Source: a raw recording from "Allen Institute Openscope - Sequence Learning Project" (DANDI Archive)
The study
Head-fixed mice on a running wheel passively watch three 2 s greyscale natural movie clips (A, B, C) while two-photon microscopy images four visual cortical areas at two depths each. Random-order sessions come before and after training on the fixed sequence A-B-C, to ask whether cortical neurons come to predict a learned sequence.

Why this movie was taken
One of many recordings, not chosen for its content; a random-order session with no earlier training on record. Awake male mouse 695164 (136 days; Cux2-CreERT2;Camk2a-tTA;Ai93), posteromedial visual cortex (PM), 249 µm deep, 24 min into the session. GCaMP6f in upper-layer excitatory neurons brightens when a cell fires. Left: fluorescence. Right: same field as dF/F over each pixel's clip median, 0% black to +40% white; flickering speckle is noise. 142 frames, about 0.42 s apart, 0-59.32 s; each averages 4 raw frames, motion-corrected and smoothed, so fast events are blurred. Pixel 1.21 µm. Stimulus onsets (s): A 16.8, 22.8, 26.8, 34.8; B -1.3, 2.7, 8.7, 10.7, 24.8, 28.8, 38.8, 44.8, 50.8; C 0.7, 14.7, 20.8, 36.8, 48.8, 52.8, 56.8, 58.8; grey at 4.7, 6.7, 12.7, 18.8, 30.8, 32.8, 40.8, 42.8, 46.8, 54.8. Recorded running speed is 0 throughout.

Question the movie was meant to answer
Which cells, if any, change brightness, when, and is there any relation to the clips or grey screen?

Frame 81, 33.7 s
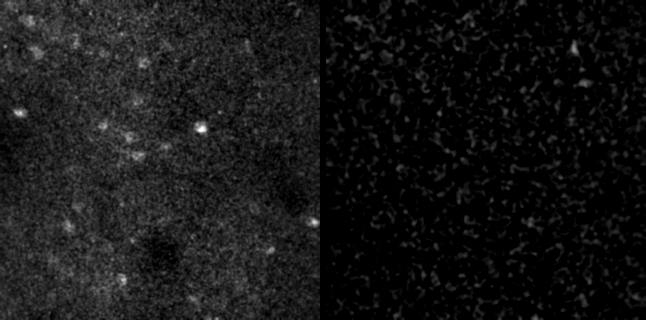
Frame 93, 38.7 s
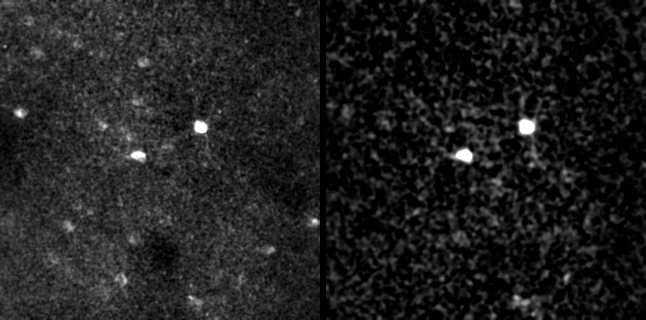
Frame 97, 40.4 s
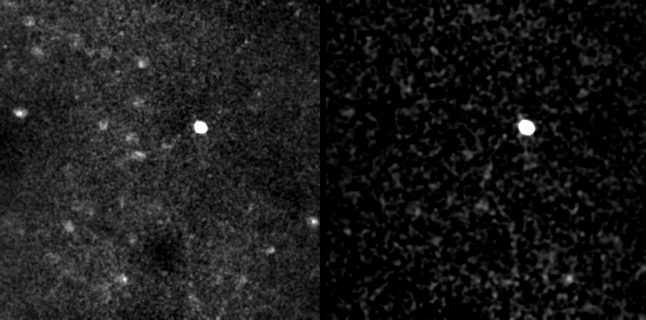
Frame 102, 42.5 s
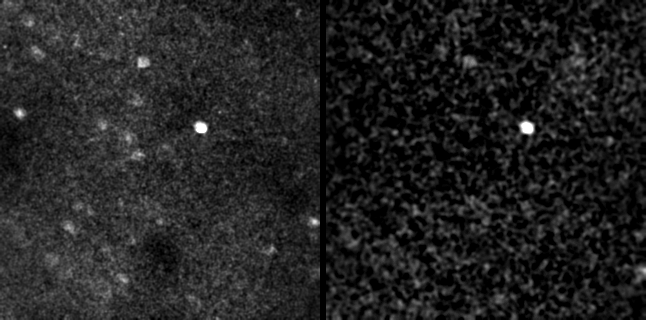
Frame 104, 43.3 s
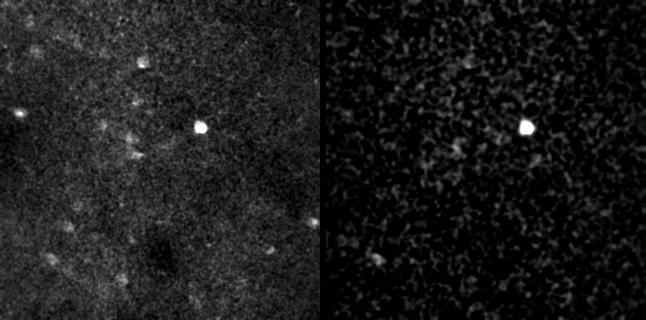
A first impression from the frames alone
One neuron stays active for about five seconds across C, B and grey, with a dip and re-burst. Seen: the soma exceeds +40% dF/F from 38.7 s, regrows at 41.7-42.1 s on grey, dips at 42.9 s, rebounds at 43.3 s and leaves only a residue by 43.8-44.6 s. Its other bursts (8.8, 29.4-30.7, 53.4 s) last about 2 s or less. Known: GCaMP6f decays in roughly a second or less after brief firing, so regrowth on grey needs new spikes. Inference: repeated bursts carried by recurrent or intrinsic drive, possibly boosted by B. The episode is striking because most other cells fire for one or two frames, and the network had no visible wave that would suggest an epileptiform event.

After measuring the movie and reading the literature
Clip-B neuron keeps re-firing into grey, once
A nerve cell that tends to fire to one film clip once stayed active for about five seconds, with fresh rises after the screen went grey, but this happened in one of nine chances, a few other cells show similarly long episodes, and the cause was not tested.

One bright layer 2/3 cell in area PM stays active for about five seconds. Its soma centre saturates the display, so I measured the rim and dendrite. The rim rises to 34% at 38.7 s, peaks at 51%, eases to 22% at 41.2 s, climbs to 37% at 42.1 s, falls to 10%, returns to 26% at 43.3 s and drops to 8% one frame later. The unclipped dendrite shows the same two regrowths. The saturated whole-soma trace, judged by a strict rule, does not. Shifts, focus and other somata exclude drift. A start 'in C' cannot be claimed: the first strong frame lies within averaging error of B onset.

The rises imply renewed spiking. This is inferred: the same cell can lose most of its signal within one frame, and models with only an initial burst fail at every decay constant tried. Averaging may merge bursts but cannot create separated rises. No network event is seen: at most four of 44 other cells were active together.

What drives the cell was not tested; there are no pupil, eye or electrical data. A link to clip B was tested. In this clip 3 of 8 B onsets coincide with its three largest episodes, a marginal association (p=0.0499 after neuropil subtraction). The same cell, recognised eight days later by place and dendrite (r=0.94), had 6 of 6 events in B (p=0.0004 or below), unrelated to running speed. Yet only 1 of 72 peaks passes in both sessions, close to the 0.6 expected from a blind scan, so the argument depends on this cell having been chosen beforehand.

The long carry-over itself did not repeat: 1 of 9 B-to-grey transitions over two sessions, and no later event above 0.84 s. Mouse state and training had changed, so this has several possible causes.

Nor is length unique: 5 of 314 events in six movies last four seconds or more, four of them in three other movies, two with strict re-bursts. It is the tail of an ordinary distribution.

I commit, at about 65%, to a strong response of a B-preferring, unreliable cell extended by ongoing firing of unknown cause; chance coincidence with B is the main rival at about 25%. No source paper was found. The nearest opened work, PMC8397750, shows sparse, gain-variable movie episodes in V1; PMC11373856 shows long timescales in higher areas. What remains new is one episode in one PM cell. The full session with pupil data would settle it.

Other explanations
1. Single burst plus slow GCaMP decay: rejected by regrowth and by fast falls in the same cell; under 3%.
2. Depth drift or motion: rejected by sub-pixel shifts, stable focus proxy, unmoved other somata, dendrite lighting with soma; under 2%.
3. Display clipping: flattens the soma peaks and hides the re-bursts rather than creating them; rim and unclipped dendrite keep the time course.
4. Spontaneous bursting that fell on B by chance: about 25%. For: one episode only; first strong frame at or just before B here, whereas responses in the later session mostly come about 0.5 s after B onset; marginal p here. Against: B preference repeats in the second session.
5. Epileptiform event: about 2%. For: Cux2;Camk2a-tTA;Ai93 had such events in 1 of 7 mice (PMC5604087). Against: those are brief and field-wide; here at most 4 of 44 other cells join.
6. Eye movement, pupil or arousal on grey: untested; recorded running was 0.
7. The reader's recurrent or intrinsic persistence 'boosted by B': a mechanism within the committed reading; untested.

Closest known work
Nearest: PMC8397750 (passages opened): V1 L2/3 cells answer repeated movies in sparse episodes, stable in time but variable in gain over weeks. Same: sparse, gain-variable, clip-locked responses in a tracked cell. Differs: V1, GCaMP6s, 30 s clip, no carry-over into grey described in the passages read. Left as new: one 5 s carry-over with re-firing in one PM cell, without a cause.
PMC11373856 (passages opened): correlation timescales in mouse visual areas including PM, longer in higher areas and similar under movie and grey. Differs: population statistics from Neuropixels, not seconds-long single-cell episodes.
PMC8060029 (passages opened): cell-attached calibration of GCaMP6f in the same Cux2 genotype in V1. Differs: calibration; no long bursts in the passages read.
PMC5604087 (passages opened): epileptiform events in these lines; brief and field-wide.
PMC2785877 (not opened, abstract only): stimulus information outlasting the stimulus in cat V1.

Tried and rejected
Tested and rejected: drift and focus change, repeated frames, single exponential decay, network-wide event, running speed as driver in the later session. Weakened: the episode being exceptional (5 of 314 events last 4 s or more); a clear start in C; the B link in this clip alone (p 0.02-0.05, label chosen after seeing the trace).
Went against my reading: strict re-burst count 0 in the clipped soma; 1 of 72 cells passing both sessions, near the chance 0.6; neuropil-subtracted soma p in the later session 0.003, which would not survive correction for 72 cells (rim p 0.0002-0.0004 would); long episode not repeated.
A clock check with other cells was indecisive: two other matched cells passed a loose criterion, and one moved its peak from 1.0 to 1.8 s, so the earlier onset here is not interpreted.
Could processing produce it? Averaging four frames and smoothing blur and merge bursts, so the number of bursts and exact onset are unknown and short gaps may be lost; neither can create two rises separated by three or more frames. Clipping lowers peaks. The 59 s excerpt of a roughly 70 min session was not selected for this, but limits the count to one episode; 'longest for this cell' holds only inside the excerpts. The dF/F median baseline does not affect timing.
Survey limits: automatic peaks include some dendrites; a check counted one other5 cell twice, fixed in a check.
Not available: unaveraged data, pupil, full session, patch recording.

